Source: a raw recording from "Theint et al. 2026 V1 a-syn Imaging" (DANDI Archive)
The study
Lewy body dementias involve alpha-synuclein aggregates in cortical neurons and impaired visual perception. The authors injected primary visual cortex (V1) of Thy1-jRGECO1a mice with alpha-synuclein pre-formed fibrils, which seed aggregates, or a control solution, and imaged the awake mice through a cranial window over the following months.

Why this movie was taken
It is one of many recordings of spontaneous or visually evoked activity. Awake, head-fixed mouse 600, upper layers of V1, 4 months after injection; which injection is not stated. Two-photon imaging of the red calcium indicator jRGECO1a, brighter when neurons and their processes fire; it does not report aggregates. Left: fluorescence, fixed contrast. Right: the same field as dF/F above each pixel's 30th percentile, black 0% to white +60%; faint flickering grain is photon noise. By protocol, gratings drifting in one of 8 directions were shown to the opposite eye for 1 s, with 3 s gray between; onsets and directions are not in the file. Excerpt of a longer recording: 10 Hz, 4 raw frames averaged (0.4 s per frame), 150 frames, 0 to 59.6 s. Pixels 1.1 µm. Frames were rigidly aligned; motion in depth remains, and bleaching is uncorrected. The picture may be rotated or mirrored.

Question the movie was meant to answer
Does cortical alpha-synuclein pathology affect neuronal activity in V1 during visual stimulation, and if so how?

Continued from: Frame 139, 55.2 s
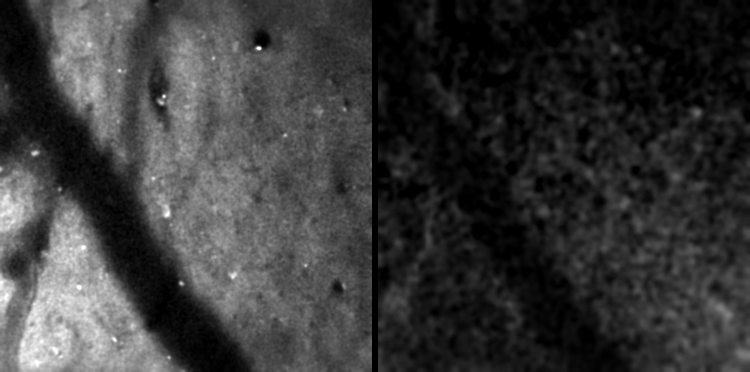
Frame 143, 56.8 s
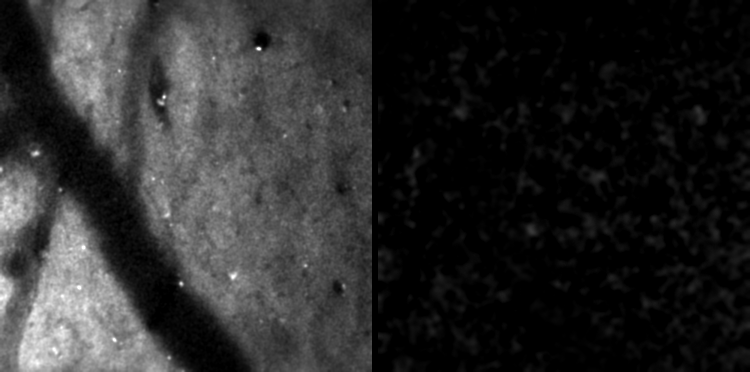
The shared activity subsides into another lull, while one compact source in the far neuropil is active for about a second. Neuropil dF/F falls from 8% to about 2% on the broad side of the large vessel by 55.6 s, lifts weakly at 56.0 s, now including tissue nearer the round dark profile, and sinks to baseline by 56.8 s. Calcium clearance is fast enough in these mice to explain even the first 0.4 s drop, although displacement may add to it. The changing distribution also weakens the idea that the 55.2 s rise marked a fixed, regionally driven patch.

The compact source, already faint at 55.2 s, is clearest at 56.0 s, with a small round glow in raw fluorescence, then fades. It lies at the place of the unit seen at 19.6 and 42.8 s, which suggests another local transient in the same dendrite or small soma. Focus could contribute, since the vessel-side punctum is weak while the middle punctum sharpens by 56.8 s.

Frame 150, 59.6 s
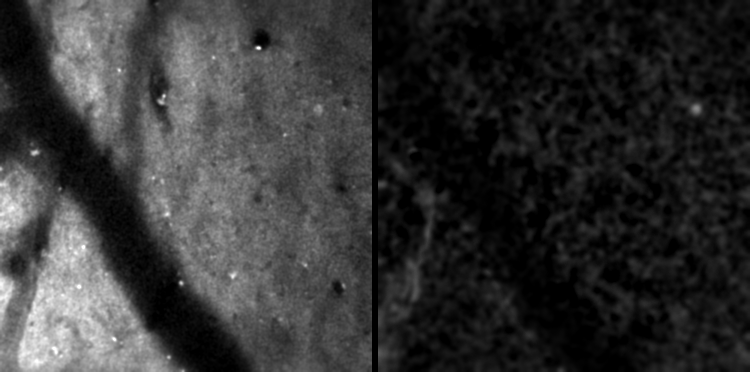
The network reaches its deepest, longest recent lull, then shows a widespread weak rise as the tissue moves. Neuropil dF/F lifts slightly at 57.2 s, falls below baseline almost everywhere at 57.6 and 58.4 s, then rises on both sides of the large vessel by 58.8 s. Shared synaptic drive could cause this, but displacement probably contributes: the branch vessel beside the wedge brightens first near its junction, then as a thin line along its length by 59.6 s. Slight narrowing is possible, though a new optical section is likelier.

The far-neuropil source, faint at 58.8 and 59.2 s, stands out by 59.6 s as the neuropil eases, with a round glow in raw fluorescence. It appears to be the source active near 56 s, so repeated activity in one dendrite or small soma is plausible. The middle punctum, still bright at 57.6 s in the silent neuropil, dims by 59.6 s, so focus remains a rival explanation. Without stimulus times, visual drive stays unproven, and this excerpt cannot show a synuclein effect.

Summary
Upper V1 is mostly neuropil here, where dendrites and axons of jRGECO1a-expressing neurons receive local and long-range input. Calcium entering during spikes or strong synaptic input brightens the indicator. Clearance is fast in these mice, with half-decays of 110 to 180 ms in somata [PMC6181368], so slower declines imply continuing input.

The neuropil alternated between lulls (6.8, 14.4, 32.4 and 58.4 s were the deepest, 7 to 11% below baseline) and widespread rises (11.2, 24.8 to 25.2, 44.8 to 45.6 and 48.8 to 49.2 s were the largest, 9 to 21%). Shared synaptic drive is the likely main cause. Stable bright puncta did not scale with the neuropil, so a change in illumination does not explain the swings. Abrupt falls do not rule out calcium, but vessel-edge rims and changed puncta show that displacement contributed to many rises.

Small compartments sometimes acted apart from the neuropil. One compact source flashed at 11.6 s, a second at 8.0 and 14.8 s, and a third in the far neuropil was bright at 42.8 s, when its surroundings were silent, and again at 59.6 s. Puncta beside the large vessel brightened strongly at 24.8 and 48.8 s, probably mainly through focus.

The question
Not at all. This movie cannot say whether synuclein pathology alters V1 activity: the injection is unknown, jRGECO1a does not show aggregates, and one clip has no control. The scarcity of active cells cannot be read as a deficit either, because this plane holds almost no somata; another session of the same mouse at 6 months, in a plane with cell bodies, shows many active ones.

The movie does show living, fluctuating tissue. Averaged over the 4 s grating period, the broad-side neuropil swings by about 3% either way, a weak rhythm that is hard to tell from chance there and clearer in the wedge. Rises near 44.8, 48.8 and 52.4 s suit it; those at 26.8 to 27.2 and 55.2 s do not. Another mouse viewing gratings repeats much more regularly at 4 and 8 s. Without stimulus times, visual responses are suggested at most, and neither normal nor abnormal activity can be inferred. Displacement further limits amplitude measurements.

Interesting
1. The far-neuropil source glows at the same place at 19.6 to 20.4, 42.8 to 44.0, about 56 and 58.8 to 59.6 s, mostly with little shared activity. Another source flashes at 8.0 and 14.8 s. Each could be one apical dendrite or small soma firing independently of its neighbours. I am fairly confident that they recur, but unsure of their identity, and focus is not fully excluded for the far one. Volumetric imaging could trace them to their cells, and known grating times would test their tuning.

2. Five puncta, three along the large vessel's broad side, one between it and the upper branch and one next to the round dark profile, brighten at both 24.8 and 48.8 s. They could be ascending dendrites sharing input, or fixed structures entering focus. They vary together across hundreds of micrometres, and in most of them the changes can be predicted from shifts in the structure of the surrounding tissue, which favours focus with fair confidence. A calcium-insensitive second fluorophore and a reference z-stack would separate these.

3. Neuropil rises often coincide with displacement, as at 25.2 and 44.8 s. Arousal or locomotion might drive both, or displacement alone might mimic part of the activity. Structural change in the tissue predicts only about a fifth of the variation in neuropil brightness, so displacement is probably not the whole cause; confidence is moderate. Running, pupil and depth tracking would test it.

